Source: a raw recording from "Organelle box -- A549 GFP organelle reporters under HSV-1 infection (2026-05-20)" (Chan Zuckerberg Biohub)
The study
A collection of live A549 human lung adenocarcinoma cells, each well carrying one of eight GFP-tagged organelle markers, uninfected or given mCherry-tagged herpes simplex virus 1 (HSV-1) at MOI 3, filmed by spinning-disk confocal.

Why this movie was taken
It is one of 16 fields of infected well C5, with GFP-tagged RAB11A (recycling endosomes); 9 fields of well D5 are the uninfected control. Nobody chose it for its content, and it may be uneventful. Top left: RAB11A GFP, the archive's maximum projection, which may not span the cells' whole depth. Top right: label-free phase reconstructed from brightfield, one plane. Bottom left: virus mCherry, which fills infected cells, one plane. Bottom right: Hoechst (DNA), one plane. There are 8 frames, at 0, 3, 6, 9, 12, 15, 18 and 21 h after virus was added; 0.349 µm per pixel. Cells can move, divide or detach unseen between frames. Contrast is fixed, gamma 0.7; the brightest parts can saturate. Bleaching, drift and focus are uncorrected. Fields of one well may overlap and are not independent replicates.

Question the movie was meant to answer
Do the RAB11A signal, cell shape, nuclear DNA stain and viral mCherry change over 21 h after virus addition, and if so when and in which cells, compared with uninfected cells?

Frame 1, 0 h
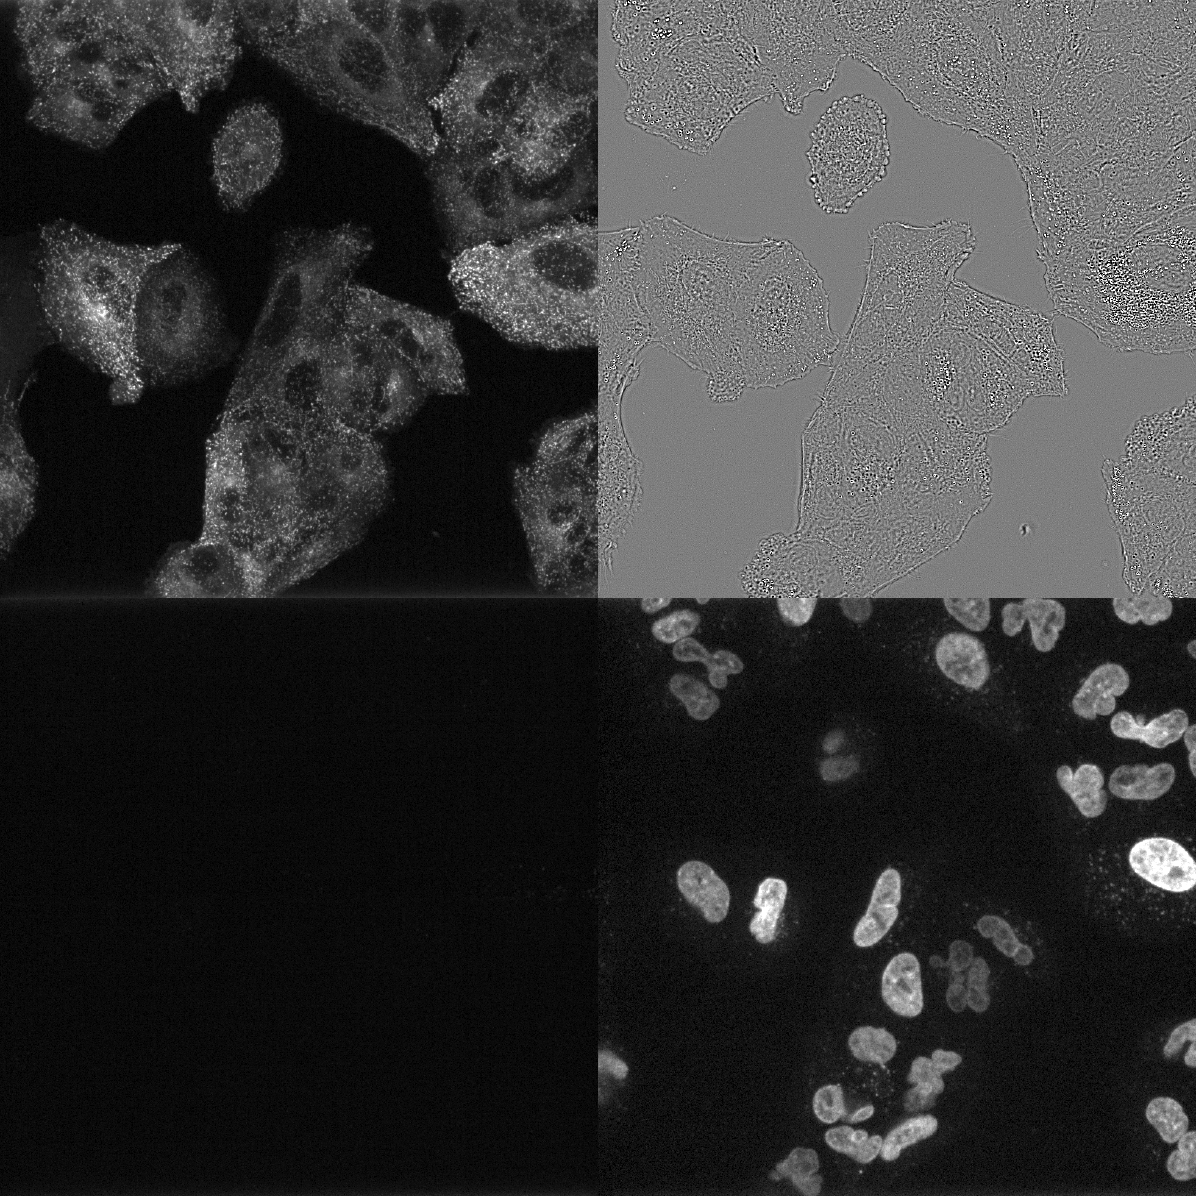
These A549 cells, a flat epithelial line from lung adenocarcinoma, are in their starting state, with no sign yet of viral gene expression. RAB11A is a small GTPase on recycling endosomes, which return internalised receptors and membrane to the cell surface, often by way of a compartment near the centrosome. Here GFP-RAB11A marks many small puncta across the cytoplasm, with brighter juxtanuclear patches in a few cells and dense puncta near some free edges. Its level differs widely between neighbours, so each cell is best compared with itself.

The cells form spread, cohesive islands with open substrate between them; one isolated cell is compact, perhaps poorly attached, and its dim, split DNA signal may lie partly outside the focal plane. Many nuclei are lobed or constricted before any infection effect is likely, so nuclear shape alone will not report the virus. Hoechst shows textured chromatin with dark, probably nucleolar, areas.

HSV-1 must deliver its genome to the nucleus and express genes before mCherry can fill a cell, so the blank virus channel means no detectable expression, not no virus bound. In other work, HSV-1 remodels chromatin and takes its envelope from endocytic and trans-Golgi membranes, with RAB11 implicated; the movie tests whether this pool changes as infection proceeds.

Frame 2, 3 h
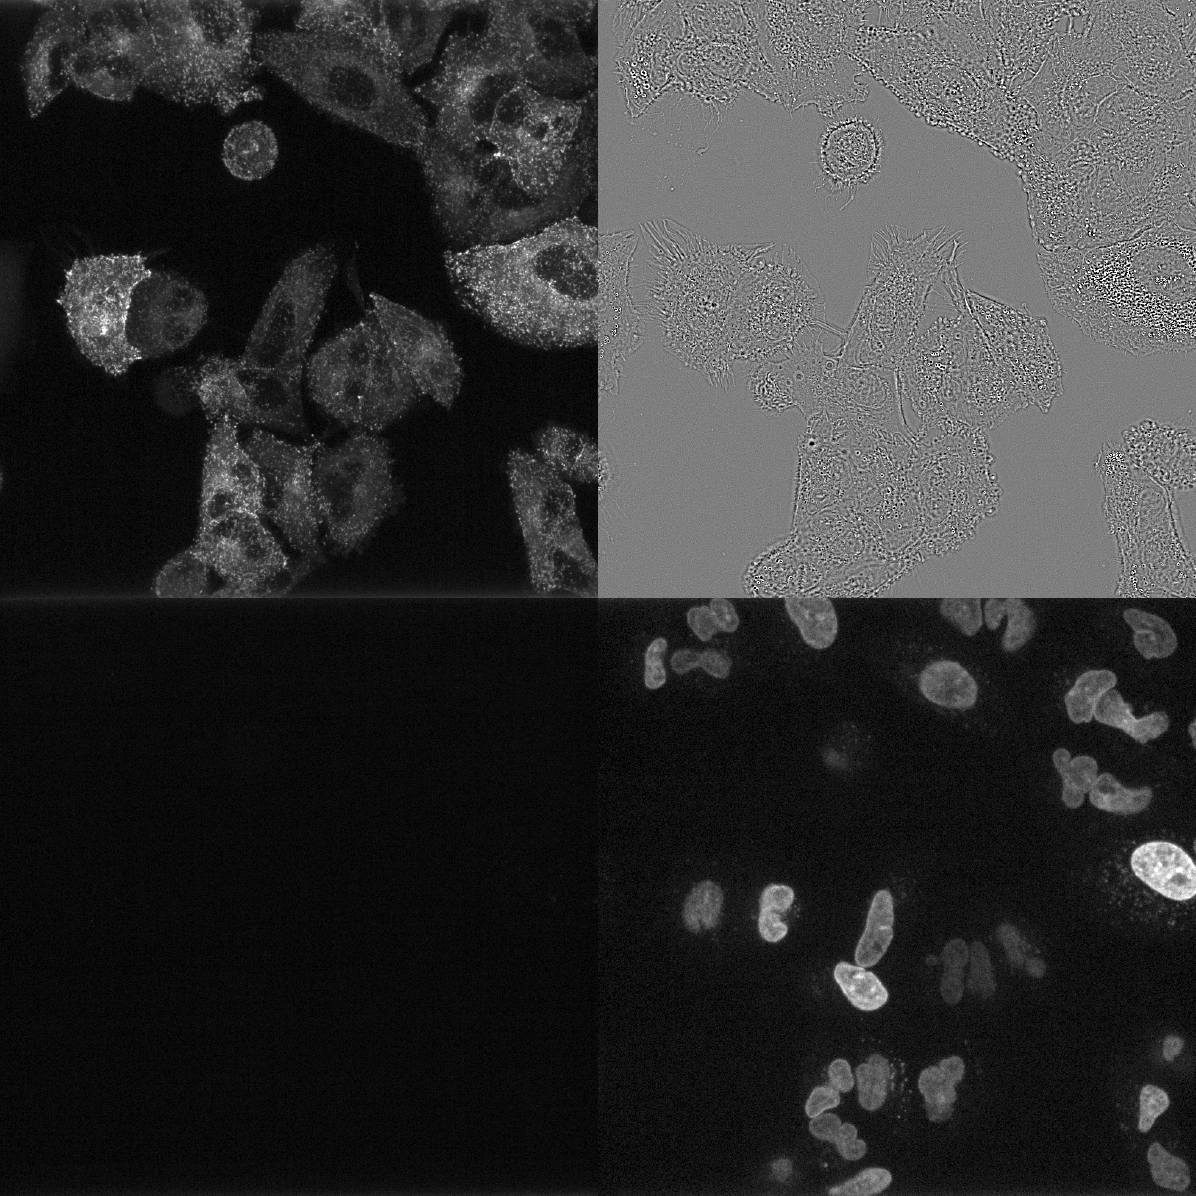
By 3 h many cells at the island edges have pulled in, well before viral gene product is detectable in them. The left pair and the upper tip of the central island leave comb-like retraction fibres, thin membrane tethers marking where the edge was anchored, and gaps open between neighbours in the central island. This probably reflects actomyosin contraction outpacing weakening adhesions. The isolated cell has rounded up, supporting its suspected poor attachment. The large cell at the right edge stays spread, so the response is uneven.

RAB11A remains punctate. It looks denser in the contracted left cell, and bright puncta line some borders in the central and right islands; compaction could concentrate existing endosomes in projection without any change in recycling.

Many nuclei stain more weakly but keep their interphase form. Uninfected nuclei also dim over these 3 h, though less, so bleaching explains part of it and thickening cells or focus may explain the rest. mCherry is undetectable in the retracting cells, with at most a trace near the noise in the isolated cell. Uninfected islands spread over the same hours, so light or culture stress alone is unlikely to drive the retraction; early infection, or something else in the virus inoculum, fits better.

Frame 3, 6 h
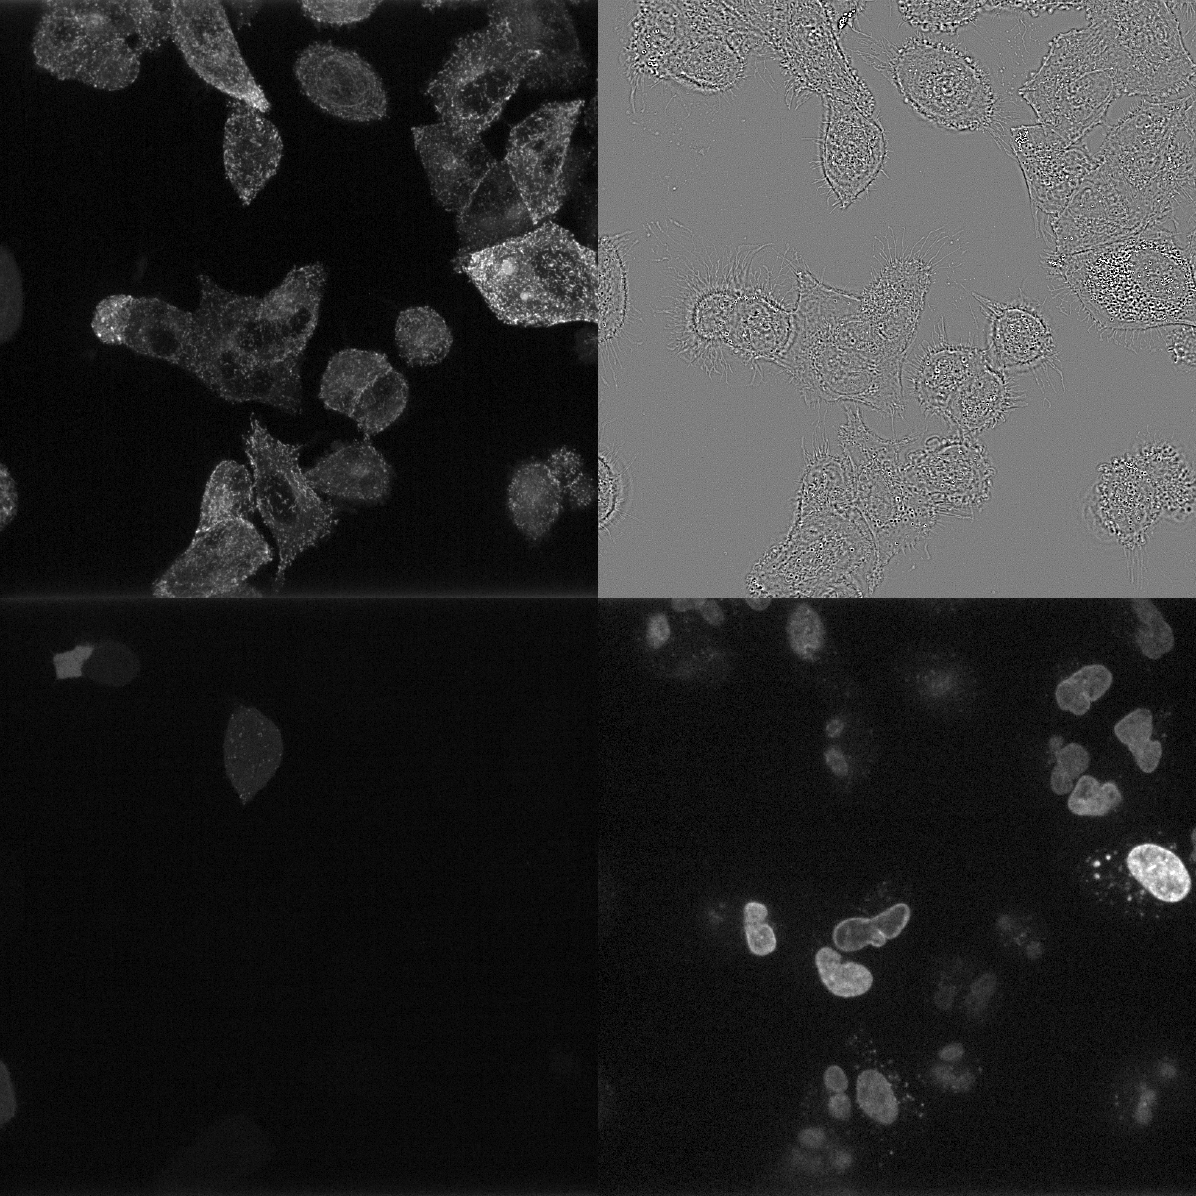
Viral gene expression has now become detectable, but only in a few cells. mCherry fills two neighbours in the upper-left island, one brighter than the other, the formerly isolated cell and one at the left margin, with a first trace in the bottom-left cell and at the lower right. This staggered onset is expected: in other work, mCherry onset varied by more than 3 h between cells even at high virus dose, mostly because of events inside the nucleus (PMC5671993).

Retraction has spread further and does not track mCherry. Central cells have pulled into a tight doublet and a single round cell fringed with retraction fibres, and the strongly RAB11A-positive left cell has shrunk to a small cap, all without detectable mCherry. Meanwhile the mCherry-positive isolated cell has elongated and touched the upper island, so its earlier rounding was reversible and is weak evidence of poor attachment. Cells now cover about 45% of the field, down from 66%, whereas uninfected islands keep spreading; contraction is therefore probably tied to the inoculum or to infection before the reporter shows, not to culture stress alone.

RAB11A stays punctate, with short streaks in spread cells and signal along some contacts; the large right cell shows two larger bright bodies, perhaps swollen or clustered endosomes. Many rounded cells' nuclei are dim and blurred, probably lifted out of the Hoechst plane rather than losing DNA.

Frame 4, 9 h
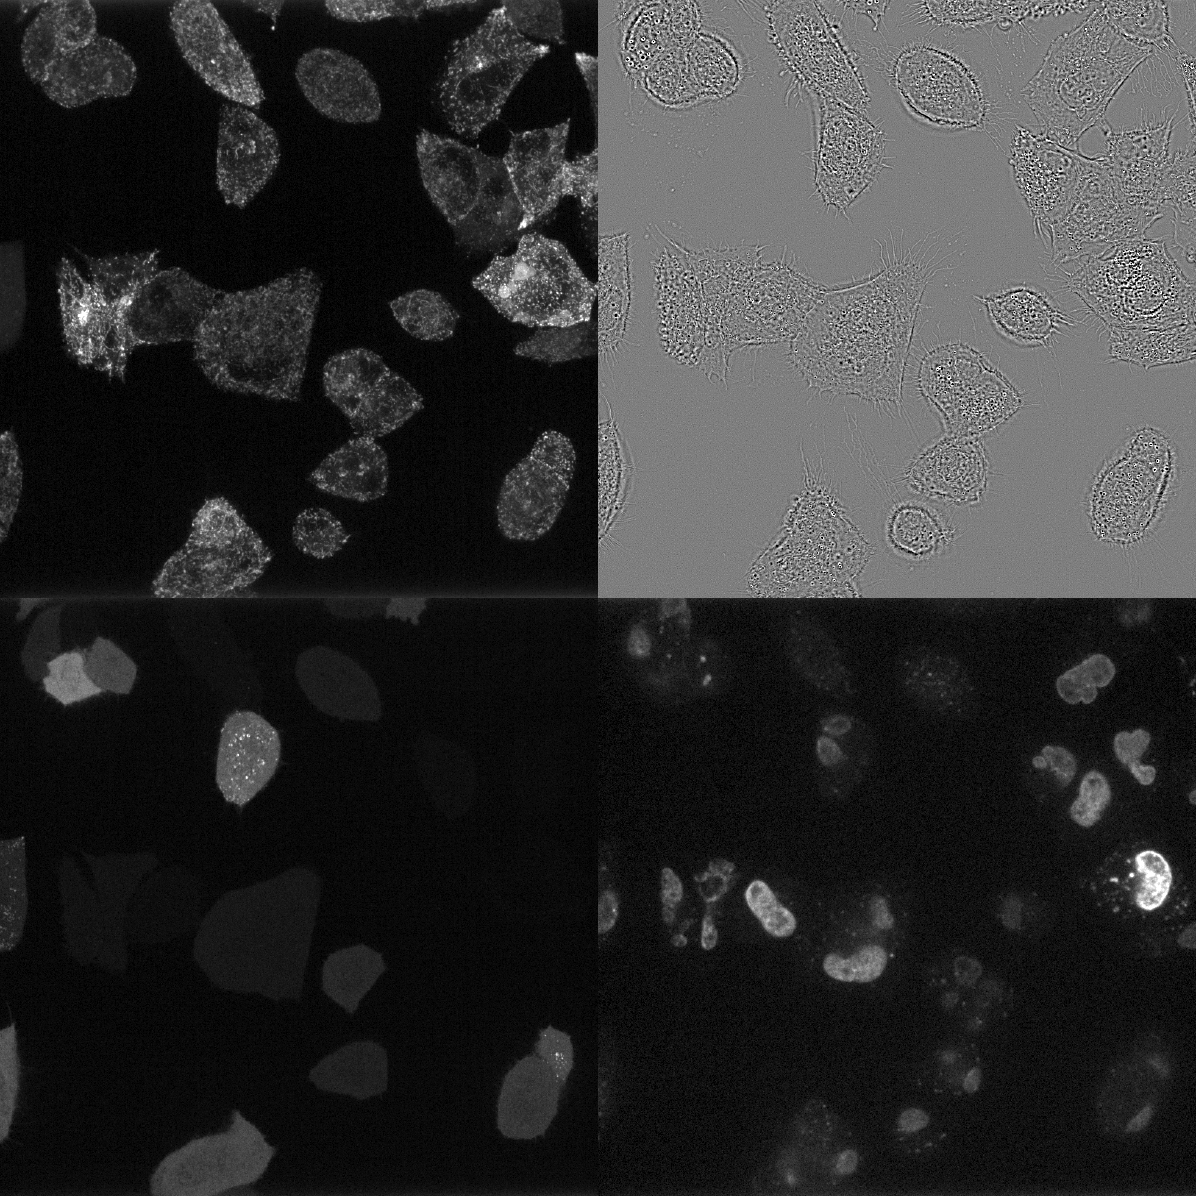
Viral gene expression has spread to cells making up roughly half of the cell-covered area, and early expressers have accumulated more product. mCherry has risen strongly in the formerly isolated cell, the upper-left pair, the bottom-left cell and the lower-right pair, and newly appears in the oval cell, one doublet member, the lower triangular cell and, faintly, across the central island. These late onsets could reflect slow first-round infection or early spread. Bright mCherry puncta in the formerly isolated cell may be viral assemblies or reporter in degradative compartments.

Shape still does not track mCherry: the strongly RAB11A-positive left cap has re-spread despite faint mCherry, so its contraction was reversible. A cleft now separates it into two cells with separate nuclei; it either held two cells already or divided unseen. One of these nuclei has a thin bright rim around a darker interior. A spread cell in the lower cluster has apparently rounded without detectable mCherry.

RAB11A forms coarser clusters in the mCherry-positive triangular cell, probably endosome clustering, but a small mCherry-negative cell is also coarsely punctate. The large right cell's nucleus is now indented on the side facing its RAB11A bodies, and its section has shrunk by about a third since 6 h, without detectable mCherry.

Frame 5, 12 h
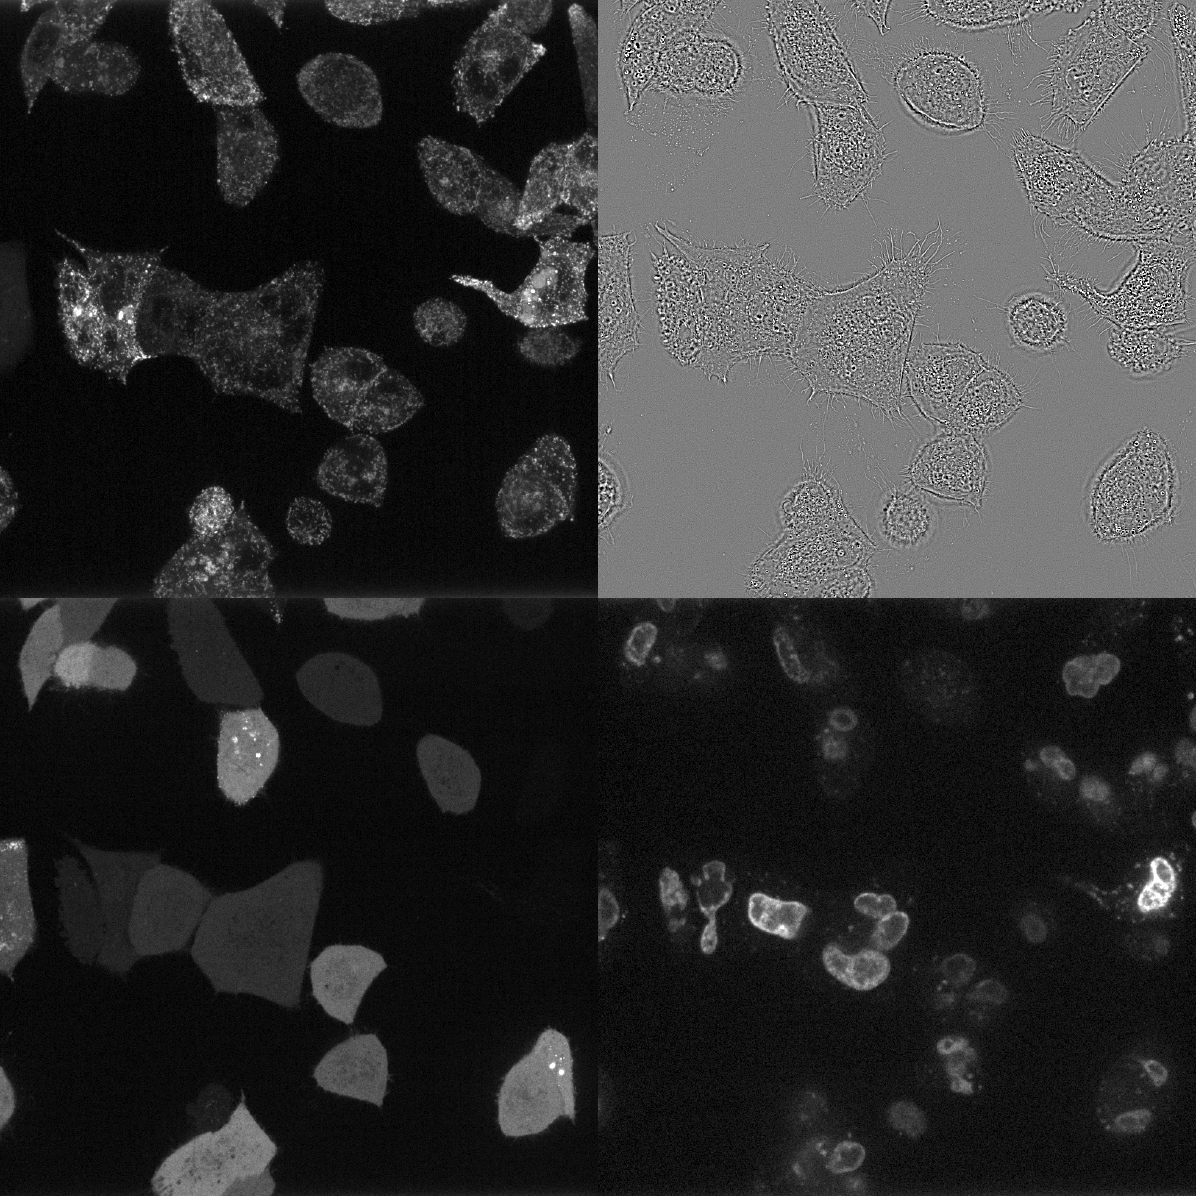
Infected nuclei now appear to be reorganising their chromatin while viral expression accelerates. In the central island, the formerly isolated cell and the elongated cell touching it, Hoechst has shifted from textured nuclei, where these were clear at 9 h, towards bright rims around darker interiors. In other work, expanding HSV-1 replication compartments push host chromatin outward this way (PMC6832731); a sharper focal plane could exaggerate it, but uninfected nuclei of the same age rarely look like this. Rims appear even where mCherry is still low, so reporter level need not track nuclear stage.

mCherry rises steeply in the triangular cell and one doublet member, yet stops sharply at the other member, so they have not fused. The formerly isolated cell's mCherry puncta are fewer and larger, suggesting coalescence.

The large right cell has retracted, leaving a RAB11A-rich tail, and a small neighbour has rounded, both without appreciable mCherry. The left pair keeps coarse RAB11A clusters while its mCherry rises slowly, but they are no brighter than at 9 h; elsewhere RAB11A remains punctate, with no uniform shift.

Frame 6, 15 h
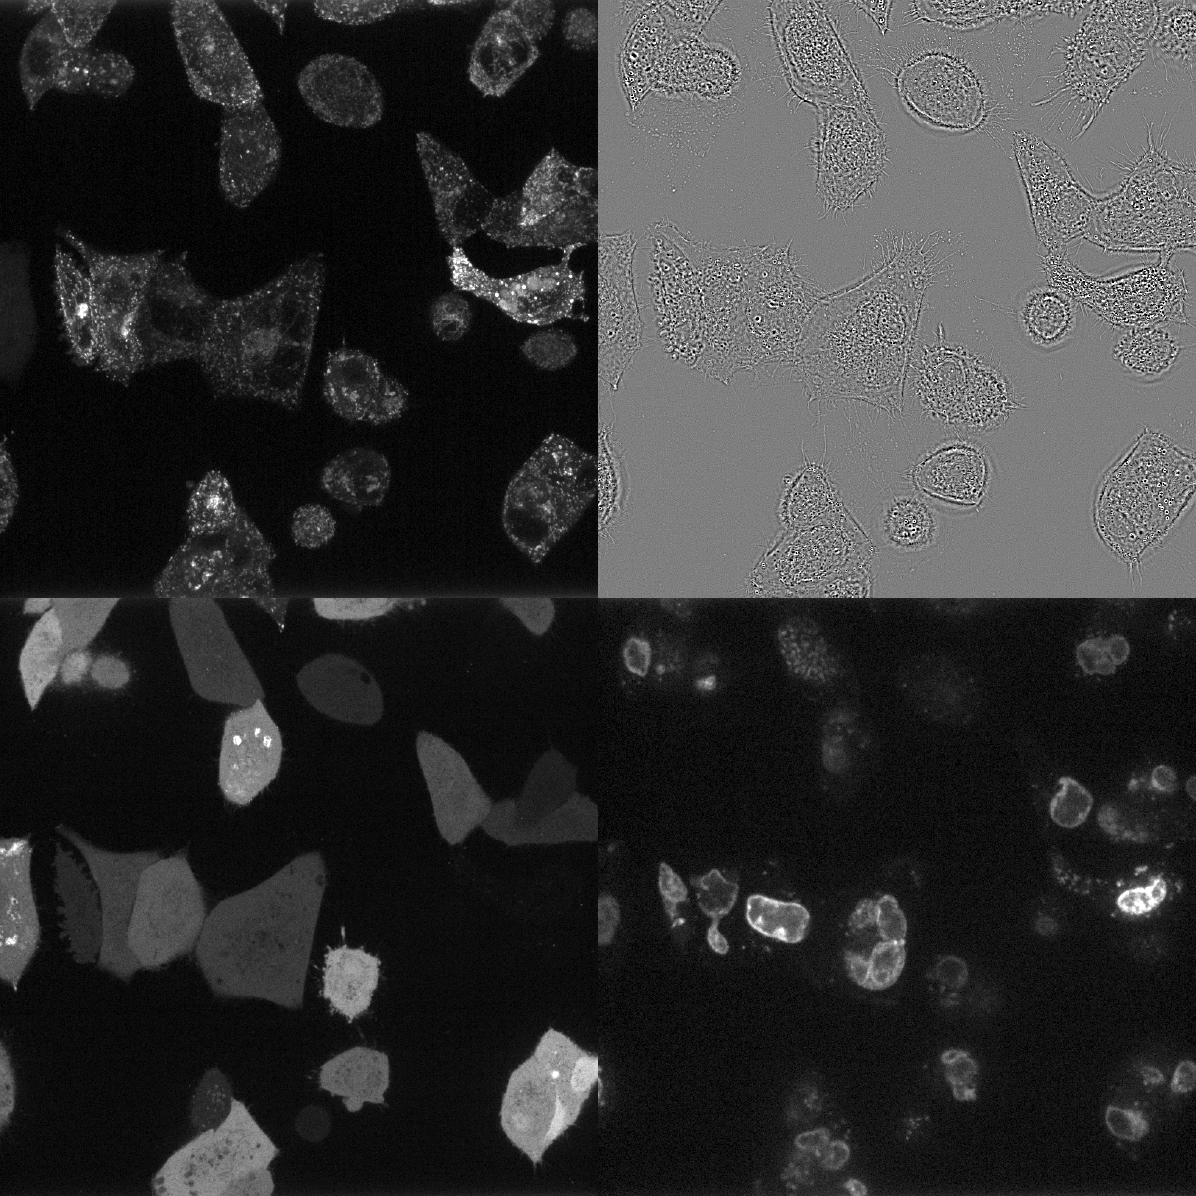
Viral expression is still recruiting cells while the stronger expressers show more damage. mCherry newly appears in two cells of the right-edge cluster and faintly in a small round cell at the bottom, and continues to rise in the central island. The bright doublet member has shrunk to a spiky, rounded body and the triangular cell has rounded, consistent with virus-driven loss of adhesion. Yet the dimmer oval cell keeps its shape, and the RAB11A-rich right cell goes on contracting without appreciable mCherry.

mCherry bodies in the formerly isolated cell have enlarged into irregular aggregates, and those in the left-margin cell, already present, have grown, supporting coalescence. Dark, mCherry-excluding spaces in the bottom-left cell are probably vacuoles.

Chromatin rims sharpen in the central island and emerge in the elongated upper-right cell, strengthening the replication-compartment reading. The elongated upper cell's nucleus is now speckled, so its earlier rim may have depended on focal plane.

RAB11A clusters coarsen slightly in the rounded triangular cell, and a bright spot gathers in the dimly mCherry-positive cell perched on the bottom-left cell. In contrast, RAB11A stays fine and even in the small round cell, and fine in the central cells despite rising mCherry, so clustering does not simply follow reporter level.

